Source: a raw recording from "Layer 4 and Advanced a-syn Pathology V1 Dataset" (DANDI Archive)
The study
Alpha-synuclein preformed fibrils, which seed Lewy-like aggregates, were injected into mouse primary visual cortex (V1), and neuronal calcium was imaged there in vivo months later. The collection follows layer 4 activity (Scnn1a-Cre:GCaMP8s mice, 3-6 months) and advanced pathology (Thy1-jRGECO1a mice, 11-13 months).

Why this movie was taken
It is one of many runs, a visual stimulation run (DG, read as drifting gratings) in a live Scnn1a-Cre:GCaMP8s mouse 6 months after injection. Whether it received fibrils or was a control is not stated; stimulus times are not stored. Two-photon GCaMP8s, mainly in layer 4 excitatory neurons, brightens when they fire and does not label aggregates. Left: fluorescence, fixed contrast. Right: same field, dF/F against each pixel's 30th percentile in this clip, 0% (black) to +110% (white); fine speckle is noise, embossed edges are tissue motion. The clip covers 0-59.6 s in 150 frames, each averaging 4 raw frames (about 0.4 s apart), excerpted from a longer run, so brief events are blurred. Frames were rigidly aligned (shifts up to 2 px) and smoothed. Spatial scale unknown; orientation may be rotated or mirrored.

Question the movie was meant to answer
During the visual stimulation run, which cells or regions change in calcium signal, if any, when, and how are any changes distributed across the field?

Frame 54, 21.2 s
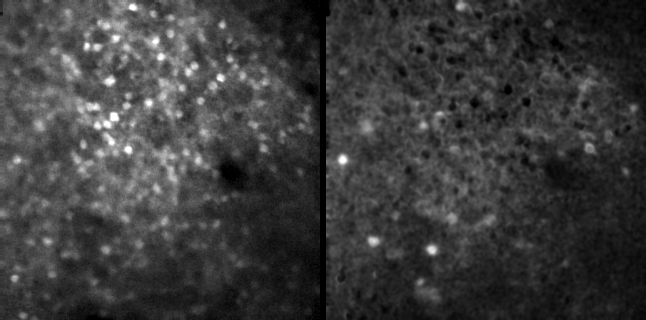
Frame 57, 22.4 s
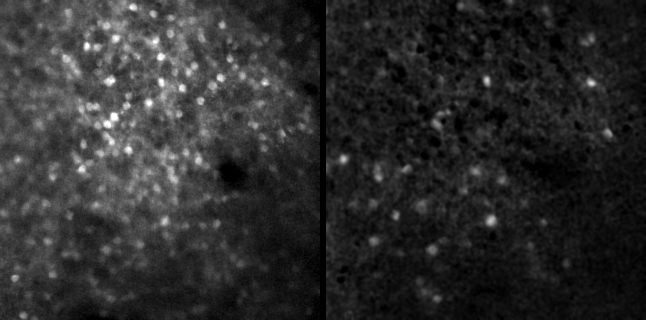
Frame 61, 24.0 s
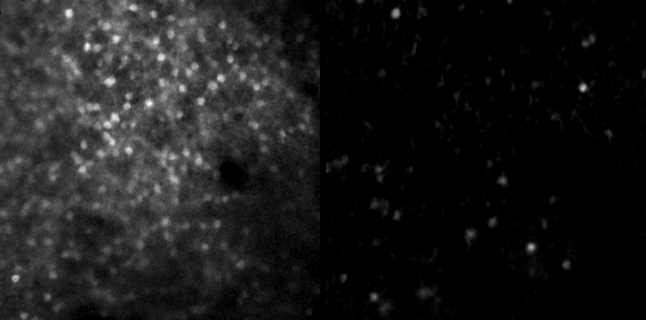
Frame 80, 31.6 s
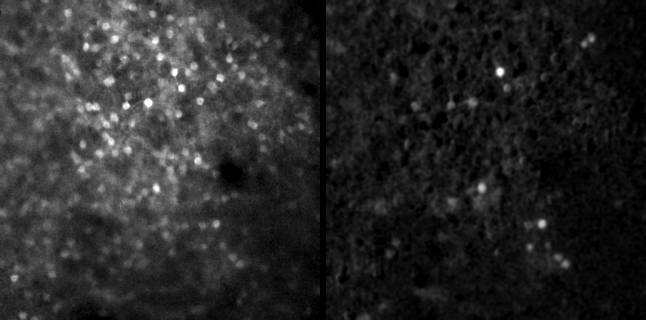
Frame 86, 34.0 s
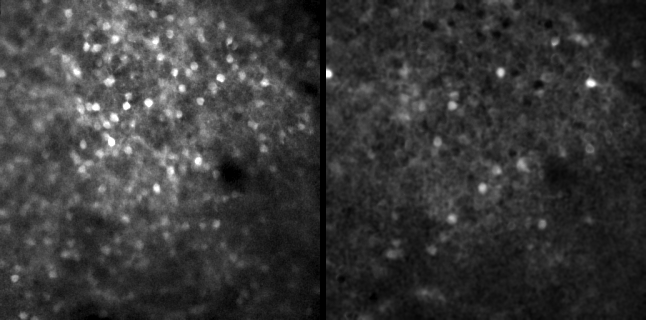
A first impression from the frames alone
The active set may leave and come back (A-B-A'), not simply turn over twice. The notes treat about 21 s and 41 s as two replacements of the active set. Comparing the sheets, several somata prominent at 42.4-44.4 s match positions active before 21 s: the upper dense-group soma with a touching neighbour (5.2-20.4 s), the thin-edge cell and the cell close to it (2.4-13.2 s), and a mid-group soma (11.6-21.2 s). They are mostly weak or absent in between, though the thin-edge position is faintly raised near 34 s. Over 21-39 s many upper dense-group somata appear as dark holes in raised neuropil, and activity favours other cells, many below the group. One reading is a reversible brain-state or stimulus-block change that selects a different set. An equally serious reading is a depth displacement from about 21 s to about 40 s, which would take one set out of focus and return it. Holes also occur at 0.0 and 6.8 s, so they do not settle it.

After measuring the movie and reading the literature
One active set pauses, then part of it returns
In one minute of imaging mouse visual cortex, 28 cells active in the first 21 seconds shared no member with 25 cells active at 24-32 seconds, and 16 of the 28 were active again after 41 seconds, although much of the later activity came from new cells and the cause was not recorded.

No record here can settle the cause: there is no z-stack, running, pupil or stimulus table. The return of the first set above chance also failed its strictest test.

What is seen is narrower than the proposed A-B-A'. Of 101 responsive layer 4 somata, 28 were active in 0-21 s, 25 in 24-32 s and 22 in 41-46 s. None was shared between first and second, or second and third; ten were shared between first and third. This exclusion survives ten processing variants with at most one shared cell. The four positions I could match to the reader's description follow its account. Sixteen of 28 first-set cells were active again after 41 s, but 12 of 22 cells at 41-46 s were new. With second-set cells removed from the pool, the overlap is ten against 8.1 expected (p 0.23), and no variant reaches 0.05. So exclusion is firm and return is partial. The complete silence lasts 8.4 s; a few first-set cells fire at 21-24 s and again near 34 s.

The depth version is weakened but not closed. At 21-24 s sharpness is lowest and half of the silent somata dim across the field; movement, a neuropil surge or both could do this. Afterwards the layout of silent somata correlates 0.97 with before, first-set cells stay nearly twice as bright as their surroundings, and second-set cells were visible beforehand. The floor of returning cells falls 12% against 1.5% for bright silent cells. Second-set cells start one by one. Against this, texture outside somata also shifts and returns. Silent-soma patterns track activity in all six movies, so this may be unresolved activity, but small focus shifts remain possible.

The trigger is untested. A 4.0 s cycle locked to run start appears in four of five grating runs and not in the spontaneous run, suggesting a grating clock, yet no block aligns across runs. The cycle weakens during the second set, which fits a state or gaze change but does not show one.

One of six clips shows the pattern, in six of nine scan settings. Nearest is PMC8376248, where V1 layer 2/3 ensembles drop out and recur; what is left is a single, short, unusually exclusive layer 4 event. Fibril treatment is unknown, so it says nothing about disease.

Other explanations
1. Lasting depth shift at 21-40 s as the main cause (about 10%). For: residual texture pattern shifts and returns; slope 0.926 in 29-33 s, but also 0.937 in A'. Against: selective dimming, visible cells, staggered onsets. Vessel area rises 680 to 696-699 (SD 14-28): uninformative.
2. Brief displacement, movement or arousal at 21-24 s, at the switch (about 70%; compatible with the best explanation). For: lowest sharpness of the clip, slope 0.872, field-wide dimming. Displacement not proven: neuropil peaks 23% up, which alone reduces contrast.
3. Stimulus order as trigger (about 30%, within the best explanation). For: 4.0 s global cycle above AR(2) surrogates in four of five grating runs (p <0.001, <0.001, 0.011, <0.001), same phase from run start (3.98, 3.97, 3.87, 0.10 s). Against: other2 p 0.13; other4 peaks at another period; the spontaneous run has none (p 0.96). The trial pattern does not align across runs and lag profiles resemble the spontaneous run. In main the cycle is weaker in B (0.23, against 0.59-0.74 in early and late clip), which would also fit a state change.
4. Chance wandering of sparse slow activity (about 20%). For: one clip of six, three of nine settings not significant, return explained by exclusion. Independent-shift nulls break shared slow state. Against: exclusion robust.
5. Fibril effect: untestable; treatment unknown.

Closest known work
Nearest: PMC8376248 (passages opened). Layer 2/3 V1 ensembles recur within and across sessions during repeated 2 s gratings or rest; only 37-42% of active neurons stay active 5 minutes later. Same: V1 cells drop out and part of a set recurs. Left as new: one layer 4 event of about 8 s complete exclusion by a second set.
PMC9481246 (passages opened): V1 response similarity falls as pupil and running change; behavioural tuning is consistent across grating blocks. Supports state as a candidate; electrodes, long blocks.
PMC5030095 (passages opened): layer 4 locomotion responses resemble layer 2/3; no switch of sets in the passages read.
PMC7318612 (passages opened): z shifts of several micrometres occur in awake V1; somata change relatively little with a few.
PMC8643497 (passages opened): more whisking-related activity and correlation in S1 of fibril-seeded mice; other area.

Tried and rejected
Whole-frame similarity mixes focus and activity. Z-scored matrices can make A and A' look alike merely because B differs; replaced by event-set overlaps with and without B cells. A check failed on a version error. Other clips of this mouse do not match the field. No shared stimulus sequence across runs. Vessel area too noisy. My earlier wording of about 18 s of quiet was too long: the complete gap is 8.4 s.
Could processing make it? Averaging 4 frames and smoothing prolong events but cannot silence the same cells; 1- and 5-frame smoothing give A-B 1 and 0. The 30th-percentile baseline does not create it (10th and 50th: A-B 1 and 0), though it affects the return (p 0.004 and 0.21). Rigid alignment cannot correct z or local warps. The 60 s excerpt of 150 s hides whether it recurs, windows were chosen from the same clip, and ROIs came from the clip's own bright pixels; the triple scan corrects only the window choice.

